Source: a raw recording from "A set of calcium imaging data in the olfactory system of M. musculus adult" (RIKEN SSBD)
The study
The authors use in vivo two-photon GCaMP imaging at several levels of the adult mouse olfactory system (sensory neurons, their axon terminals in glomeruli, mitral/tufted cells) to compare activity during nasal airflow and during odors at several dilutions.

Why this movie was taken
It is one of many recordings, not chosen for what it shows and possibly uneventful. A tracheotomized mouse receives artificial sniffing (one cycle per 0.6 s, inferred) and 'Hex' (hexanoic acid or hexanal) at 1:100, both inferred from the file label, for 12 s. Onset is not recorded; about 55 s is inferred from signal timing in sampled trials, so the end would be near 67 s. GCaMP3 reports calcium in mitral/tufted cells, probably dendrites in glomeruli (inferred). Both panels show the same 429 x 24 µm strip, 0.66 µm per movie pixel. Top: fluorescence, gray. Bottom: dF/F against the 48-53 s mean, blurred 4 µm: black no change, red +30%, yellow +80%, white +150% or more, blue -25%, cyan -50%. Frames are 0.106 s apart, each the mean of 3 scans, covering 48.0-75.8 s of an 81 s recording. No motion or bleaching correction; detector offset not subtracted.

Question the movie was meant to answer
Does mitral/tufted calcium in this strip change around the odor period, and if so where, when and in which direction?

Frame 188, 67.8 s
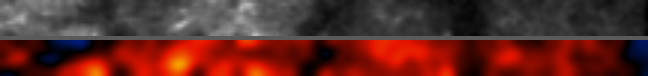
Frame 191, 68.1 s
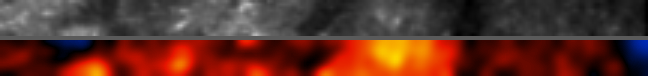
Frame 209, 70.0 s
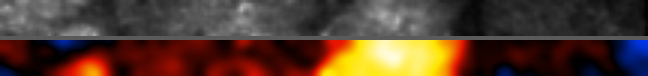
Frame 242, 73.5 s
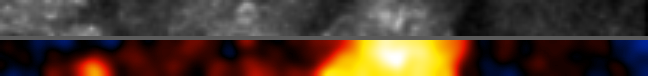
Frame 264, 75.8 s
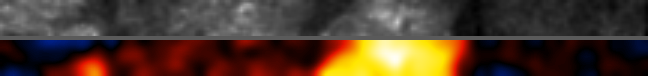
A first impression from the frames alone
One glomerulus is re-excited after the inferred odor end and stays active for about 8 s while its strongly driven neighbour recovers. Seen: mitral/tufted GCaMP3 in this patch falls to about 13% at 67.6 s, climbs in sniff-sized steps to about 130% by 69.1 s, and still pulses at about 100-110% at 75 s. The adjacent strong patch falls to 10-25%. The rise fills the same footprint as the onset response and stops at the same borders, so it is the same glomerulus and not motion. The notes record the same divergence in three other recordings of this strip. Inference: the very sensitive sensory axons may be in depolarization block or saturated at 1:100 and released as odor thins. Alternatives are a true off-response, or release from lateral inhibition by the strong glomerulus. Pulses on every sniff favour renewed sensory input over rebound alone.

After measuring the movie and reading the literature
Smell map unit reactivates after odor ends
In four of four recordings of one mouse brain strip, one smell-processing unit missed a single sniff as a strong odor was apparently withdrawn, then pulsed with each sniff at more than twice its late-odor level until the clip ended about 8 seconds later, while its neighbours recovered; the cause was not tested, but a similar rebound is already published.

What could not be tested comes first. There is no blank valve trial, weak odor, sensory axon movie or odor trace, so the cause is inference, and all four recordings show one strip with one odor and dilution.

The first reader saw one glomerulus come back to life after the odor apparently ended. That is confirmed in four of four recordings. Its mitral/tufted calcium jumps at 55 s, loses 71-77% of that response during odor while its strong neighbour loses 22-31%, dips near 67.6 s, then pulses with each sniff to the last frame at 2.1 to 2.7 times its late-odor level. The neighbours return close to baseline. Image shifts cannot imitate the rise, and the unknown black level changes the percentages but not their order. Averaging three scans blurs timing slightly; the clip stops before the response ends.

Measuring sniff by sniff adds a detail. In one sniff, starting near 67.0-67.2 s, this glomerulus does not rise at all, four of four. In the same sniff the weak far patch makes its largest rise after 57.5 s, four of four. The glomerulus then resumes, growing over about three sniffs. The strong neighbour's response is small or zero then too, so a flow transient at the valve could explain this step, though not the sustained activity of one glomerulus.

Why does it return? Pulses at the sniff frequency suggest continued sensory drive, most simply odor lingering in nose or tubing. A very sensitive glomerulus, partly silenced by strong odor, would recover as odor thins. The nearest paper opened, PMC11633753, reports this kind of event: the most sensitive glomerulus adapts almost completely to strong odor and rebounds afterwards, and its axons show the same adaptation with local inhibition blocked, modelled as depolarization block.

Several measurements do not help that reading. Pulses persist during odor, so block would be partial. Onset timing does not show that this glomerulus is the more sensitive one. Recovery from block does not by itself predict a silent sniff. The rival, release from inhibition (PMC11908152), is also unsupported in the plateau, where the two glomeruli do not anticorrelate in any movie, but it is not excluded.

So this is a clear, repeatable case of a known rebound. What remains new is its sniff-by-sniff sequence, in one strip only. The source paper was not found; file labels suggest that its Figure 5 or S5 may plot this series. Deciding tests: weak dilutions, a blank valve trial, axon imaging and an odor sensor at the nose.

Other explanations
1. Release from inhibition within or between glomeruli, with residual odor (about 25%). For: G2 grows as G1 collapses; PMC11908152 ascribes falling high-dose responses of sensitive glomeruli to inhibition. Against: in the 60-66.4 s plateau, where G1 declines in all four movies, sniff means of G1 and G2 do not anticorrelate (r 0.98, 0.51, -0.05, 0.53), though shared input or drift can mask inhibition. Not excluded.
2. Valve or flow artefact, or contaminant in the clean line (about 7% for the sustained activity; about 40% for the single silent sniff). For: the silent sniff and far pulse sit at the switch, and G1's rise is also small or zero then; no blank. Against: only one glomerulus stays active.
3. Off-response or rebound without residual odor (about 5%). For: off cells exist (PMC3578271). Against: sniff-locked pulses to the clip end.
4. Raised gain to airflow alone (about 3%). For: G2 has sniff-locked baseline activity, amplitude 4-6. Against: 11- to 16-fold larger after odor.
5. Motion, focus, saturation, display, splicing (under 1%): checks. Each frame averages 3 scans (0.106 s), which blurs timing within a sniff but cannot create a rise in one patch. The clip leaves out the last 5 s, so the end of the response is not seen.

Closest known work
PMC11633753 (opened), the nearest: mouse mitral/tufted glomeruli, GCaMP6f, ethyl tiglate. Same: the most sensitive glomerulus responds steadily to weak odor, adapts almost completely to strong odor and shows a delayed rebound after it ends (1.35 dF/F, N = 9); the adaptation appears in sensory axons with local inhibition blocked and is modelled as depolarization block. Differs: head-fixed mice without imposed sniffing, other odorant, block below baseline. Left as new, in the passages read: partial block with sniff pulses, and the one-sniff silence with a far-patch pulse.
PMC11908152 (opened in passages): nearly half of mitral/tufted glomeruli rise then fall with dose, explained by inhibition; no rebound found with the words searched.
PMC8059884 (opened in passages): glutamate input may return slowly after offset; hexanoic acid is cited for a slowly rising case. No dip and re-excitation found.
PMC3578271 (opened in passages): transient off responses in juxtaglomerular cells.
PMC9352350 (opened in passages): hexanal listed with a single very sensitive dorsal glomerulus at about 7E-10; low doses only.
PMC5890244 (opened in passages): M72 mitral/tufted cells; first sniff after onset only.

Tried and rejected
My first pass used fixed regions that were misplaced in FOV2_6 (strip shifted 27 px; footprint r only 0.78 there, against 0.95-0.98 elsewhere); a check realigns them and the result holds. Onset order as a sign of high sensitivity: G2 crosses +30% 0.02-0.07 s before G1, but at 20% of maximum they tie; not used. Anticorrelation of G1 and G2 as a sign of inhibition: not found. Fine structure within G2, plateau against late: r 0.37-0.87, so the same dendrites are not proven. G2 sniff phase is 0.03-0.11 cycle later after offset, near the sampling limit. A G1 pulse in the silent sniff, read from fixed regions (13, 0, 31, 9), is not reliable: 14, 0, 6, 10 after alignment. Two of five G2 slices in FOV2_9 keep 17-32% of the prior rise in the silent sniff; all other slices in four movies are zero. Dark gap and seam traces have a near-black baseline. Drift of the baseline image is up to 7 px in FOV2_10, so its display panel has edge artefacts. Weak-odor or blank controls: none offered. Afterimage paper: not returned.

